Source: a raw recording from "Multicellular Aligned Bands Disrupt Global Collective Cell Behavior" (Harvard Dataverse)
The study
The authors confine cells, by the record primary pig aortic valve interstitial cells (inferred from the paper; files are unlabelled), to circular collagen islands, nominally 400 µm across, printed on polyacrylamide gels of about 20 kPa, and follow how the cells organise over days. Separate experiments cover untreated islands, time-lapses and calcium depletion.

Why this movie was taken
It is one of several islands imaged daily with calcium depleted by 1 mM EDTA (a calcium chelator) from 24 or 48 h after seeding; this one is in the 48 h group (group read from the authors' slides, dose from the paper). Grey is 20x phase contrast, with no fluorescent marker; one panel, 0.70 µm per pixel, field 694 µm. Four frames at one stage position: culture day 1 (0.0 h, about 24 h after seeding), day 2 (23.9 h), day 3 (47.1 h) and day 4 (70.8 h). EDTA is inferred to be added just after frame 2 and kept to the end. Images were binned 2x2, background-evened, set to one fixed contrast and not registered. Single cells cannot be followed between frames; focus, contrast and position vary.

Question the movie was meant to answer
How are the cells arranged on the island each day, and does anything change after calcium depletion?

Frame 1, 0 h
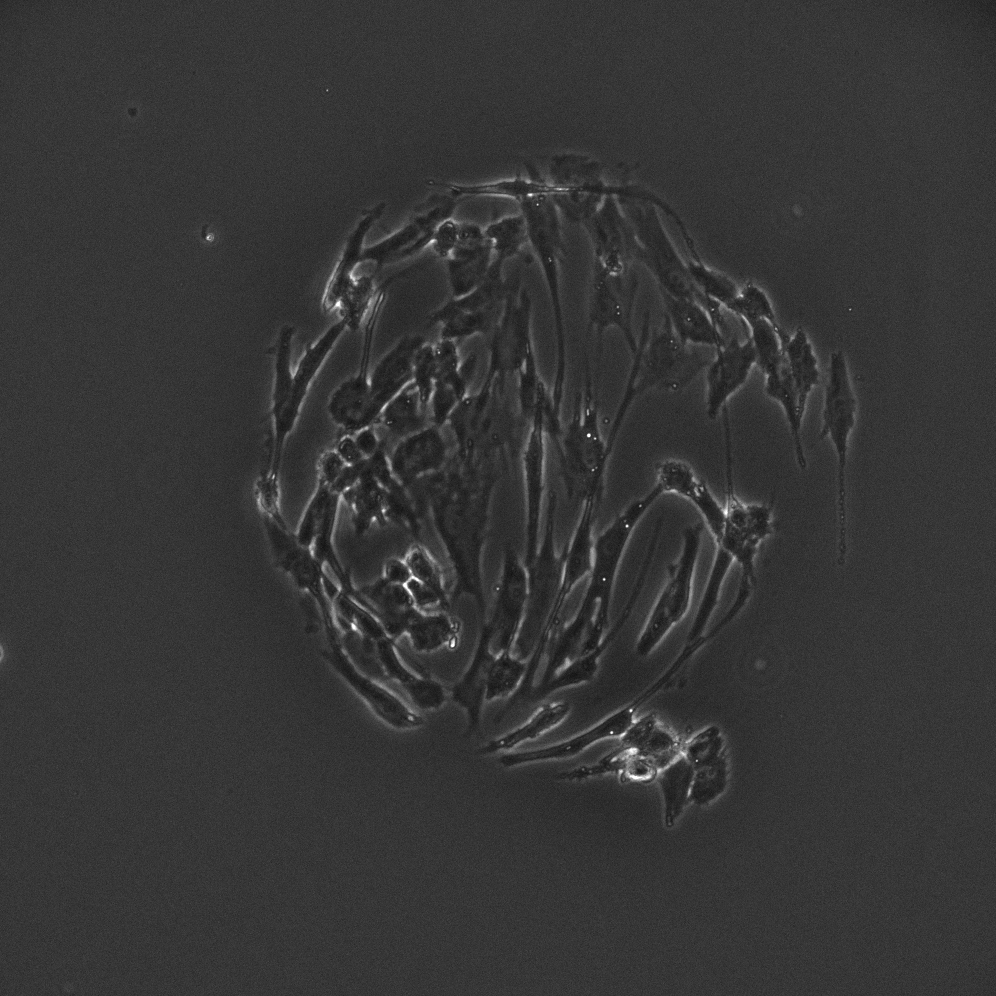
Valve interstitial cells, the fibroblast-like cells that maintain collagen in aortic valve leaflets, are one day into settling a collagen island on a soft gel. In other work, such cells grip collagen through integrins, pull on it with actomyosin, and join neighbours through cadherins, whose adhesive domains need extracellular calcium. Because bare polyacrylamide resists attachment, the collagen edge acts as a boundary that can steer cell shape and let tension pass between cells. Depleting calcium after the next frame tests whether the arrangement depends on those junctions, although EDTA also removes magnesium and can weaken integrin adhesion.

At this point the cells have attached and spread but have not formed a continuous sheet: wide cell-free gaps remain, and many cells are long spindles with thin processes reaching toward neighbours. Order is already local. Cells along much of the rim lie parallel to the edge, probably because they find no adhesive ligand beyond it, whereas those in the interior run mostly side by side across the island. Small clusters of compact cells share tight borders on one flank, so cell contacts exist, though phase contrast cannot show whether cadherins hold them. A few cells sit at or just past the apparent margin, suggesting imperfect confinement or uneven collagen printing.

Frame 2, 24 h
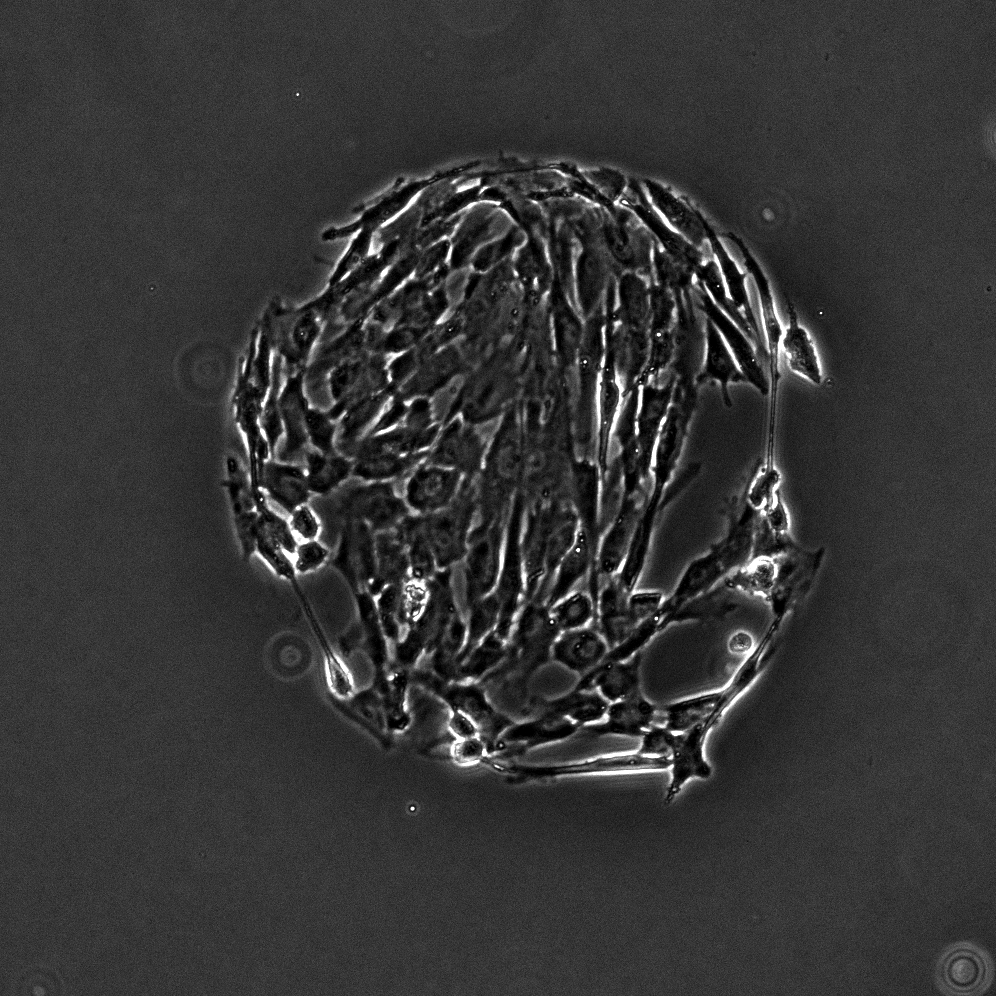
Over this day, still without EDTA, the valve cells have turned a sparse network into a nearly continuous layer. Spindles that had bare gel between them now lie flank to flank, with only narrow slits left. Division, further spreading and migration could each contribute, and daily frames cannot separate them. A few rounded, refractile cells may be dividing or detaching.

The local order persists as the layer fills. Cells along the upper rim curve with the edge, the right half of the interior keeps its parallel bundles running across the island, and the left half is more polygonal and less aligned. The gel outside stays almost bare, so the collagen boundary is largely confining the cells.

Larger gaps remain along the lower and right margins, where thin cells span between anchored clusters as straight chords rather than following the arc. This suggests they are under tension, probably from actomyosin pulling between adhesions. This is the baseline for calcium depletion.

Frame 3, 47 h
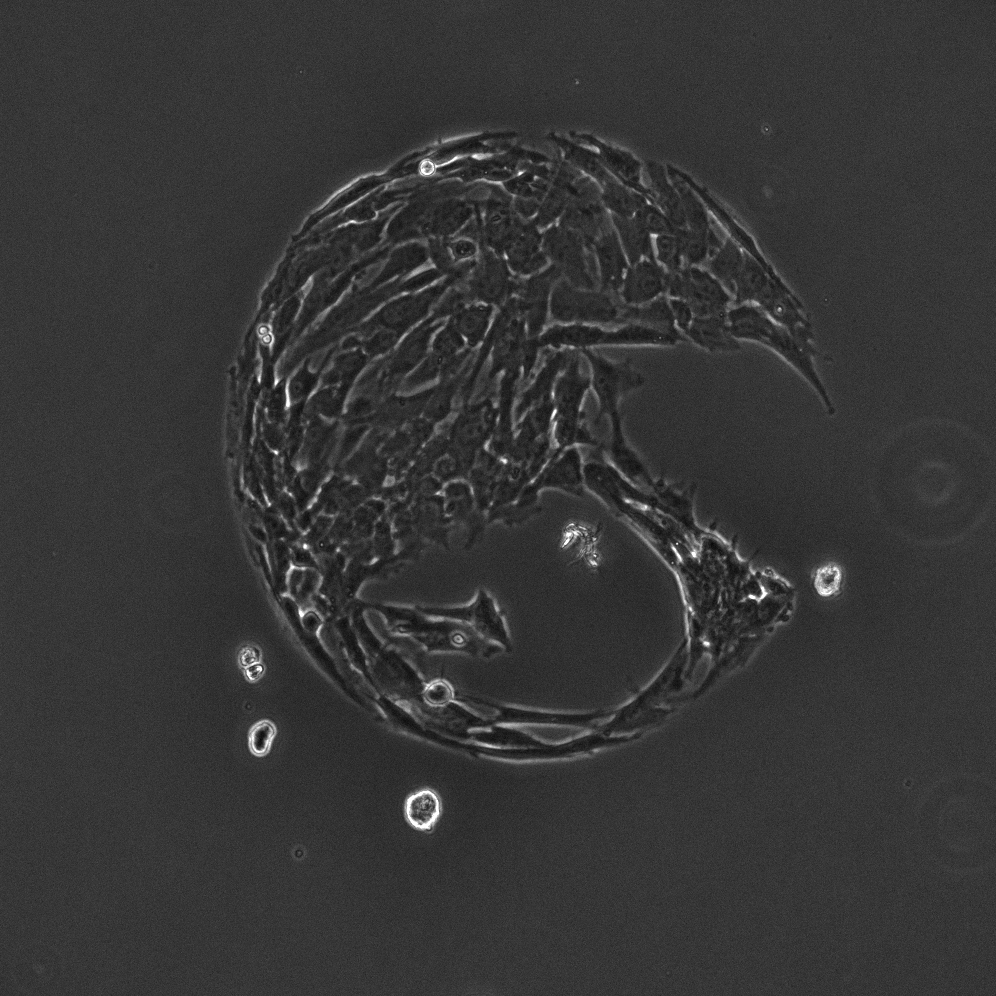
In the first day of presumed EDTA exposure, the valve cell layer has broken open rather than dispersed into single cells. The bare share of the island has risen from about a tenth to more than a fifth. The lower interior, including the lower ends of the parallel bundles, was covered a day earlier and is now a large hole, and the right-hand gap has widened into a notch. The remaining cells are still closely packed with narrow borders. A multicellular strand and the lower rim band meet at a cluster on the right, and their smooth, concave inner edges suggest that tension still passes between cells.

Probably actomyosin pulled the layer apart where cohesion or anchorage was weakest. EDTA may have weakened cadherin junctions or integrin grip there, but it need not have: three other islands given EDTA at the same culture age stayed nearly covered over this day, and crowded smooth muscle sheets can tear open by their own contractility (PMC10008632). Spiky free margins could be retraction fibres or new protrusions. Rounded cells outside the island may have detached, though they could be settled floaters.

Order has been lost mainly on the right, where the cells that ran in parallel bundles are now polygonal or turned along the torn edge. Left-hand cells keep their oblique common direction, and rim cells still run along the edge, with the lower ones now following the arc instead of cutting straight chords.

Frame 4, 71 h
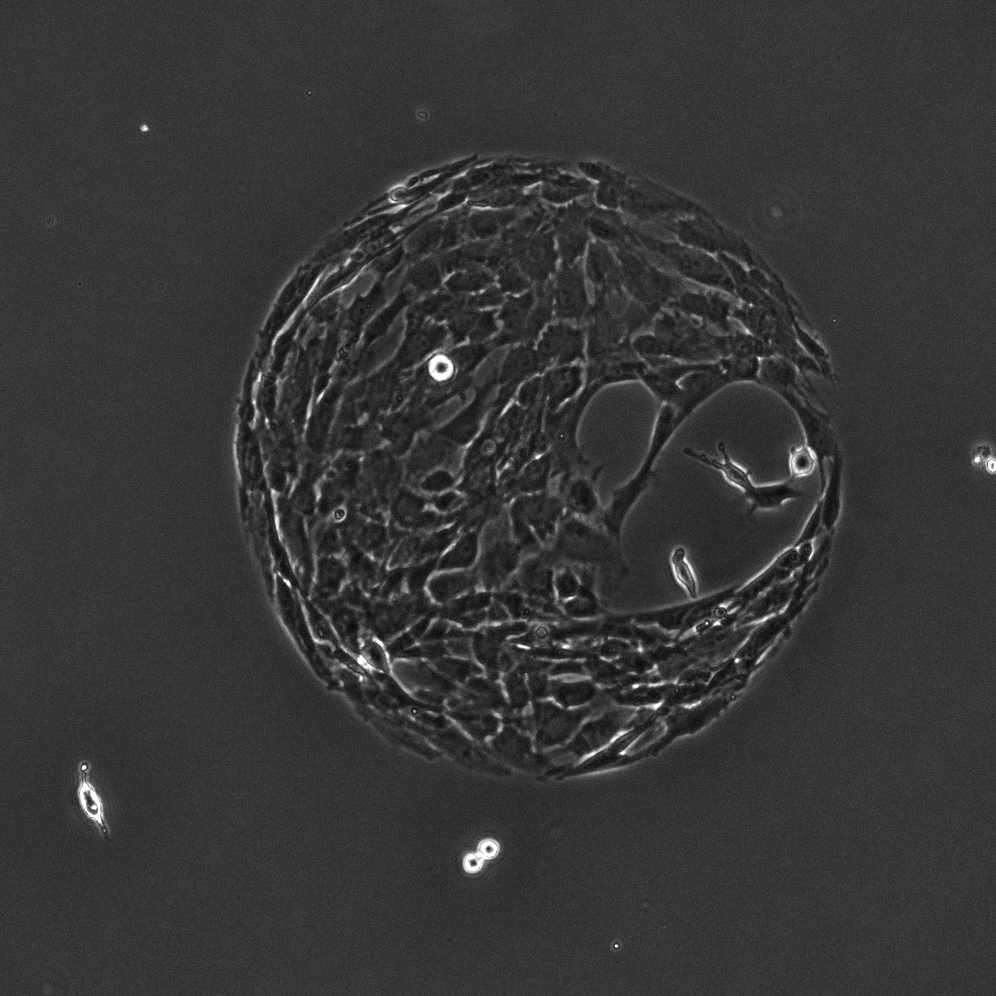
The valve cell layer has largely repaired itself, although EDTA is presumed still present. The thin lower rim band is now a broad, multi-row sheet joined to the interior, and cells again follow the right-hand edge, closing the open notch. The bare share has fallen from more than a fifth of the island to about a tenth, close to its level before EDTA, leaving an enclosed gap crossed by one slender cellular bridge. Migration, spreading and division could each have contributed.

This recovery argues against a lasting loss of adhesion on this island: the cells still grip collagen and pack tightly. Probably 1 mM EDTA leaves some free calcium in normal medium, or integrin adhesion and remaining contacts suffice; in patterned rat fibroblasts, the chelator EGTA reduced cell-cell adhesion without changing traction on the substrate (PMC8478414). The gap's mostly smooth, concave edges suggest the rim and bridge still bear tension. Inside it lie a branched cell and a refractile, unbranched spindle, perhaps migrating or poorly attached.

Order is now clearer by region: nearly all rim cells run around the circumference, several rows deep, whereas interior cells are more polygonal. Those on the left still share an oblique direction, while those on the right have none. Circumferential edges also form without chelation in other fibroblasts (PMC8478414), so whether low calcium shaped this pattern needs untreated islands.

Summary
Valve interstitial cells grip the collagen island, pull with actomyosin and pack against neighbours, so their arrangement reflects a balance between tension, anchorage and contacts, with the collagen edge as boundary. At 0 h, one day after seeding, separate spindles already followed much of the rim and ran side by side across the interior, with wide gaps. By 24 h they formed a nearly continuous layer with about a tenth of the island bare, aligned along the upper rim and right-hand interior, more polygonal on the left, and strung as straight strands across gaps at the lower and right margins. At 47 h, about a day into presumed calcium depletion, more than a fifth was bare, mostly a hole in the lower interior and a notch on the right. The remaining cells stayed closely packed, joined by a strand and rim band whose concave edges suggest tension. By 71 h cells had refilled the island to its earlier coverage around an enclosed, bridged gap, and a broad circumferential rim surrounded a more polygonal interior. Probably contraction tore the layer where adhesion was weakest, and migration, spreading or division then repaired it.

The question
Partly answered. The daily arrangement is clear: sparse and locally aligned at 0 h, nearly confluent with parallel interior bundles at 24 h, torn at 47 h, and largely refilled with a several-row circumferential rim at 71 h. Something does change after presumed calcium depletion: the layer opens between 24 and 47 h, and the right-hand interior bundles lose their common direction and do not regain it by 71 h. Yet the cells neither scatter nor lose rim alignment, and coverage recovers. The tear is not a general response to this treatment: three other islands given EDTA at the same culture age did not tear, and two of them kept a parallel interior. Contractile smooth muscle sheets can also open holes unaided (PMC10008632). Unlabelled junctions, daily sampling and no untreated comparison therefore leave the cause of the tear, and any role of EDTA in the final pattern, undecided.

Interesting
First, the layer recovered while EDTA was presumably present, whereas on two islands given EDTA a day earlier the cells had thinned and drawn apart by culture days 3 and 4, though they stayed attached and aligned. A denser layer at the time of chelation may resist better, but dish and exposure time also differ, and enough free calcium may have remained here. Measuring free calcium daily, staining cadherins and integrin adhesions, and varying density at a fixed EDTA time would test this.

Second, the right side held some open space in all four frames, so early sparse coverage may mark where the layer later fails. The link is weak: only a small patch was bare at every visit, and the lower interior that opened at 47 h had been covered at 24 h and was mostly recolonised, arguing against missing collagen there. Fluorescent collagen and gap maps across many islands would test it.

Third, the lower rim changed from straight chords at 24 h to a curved band at 47 h and a multi-row sheet at 71 h. The band may carry circumferential tension and template later alignment. The change is clear, the mechanism a guess. Traction maps, laser cuts, myosin inhibition and frequent time-lapse would test it.

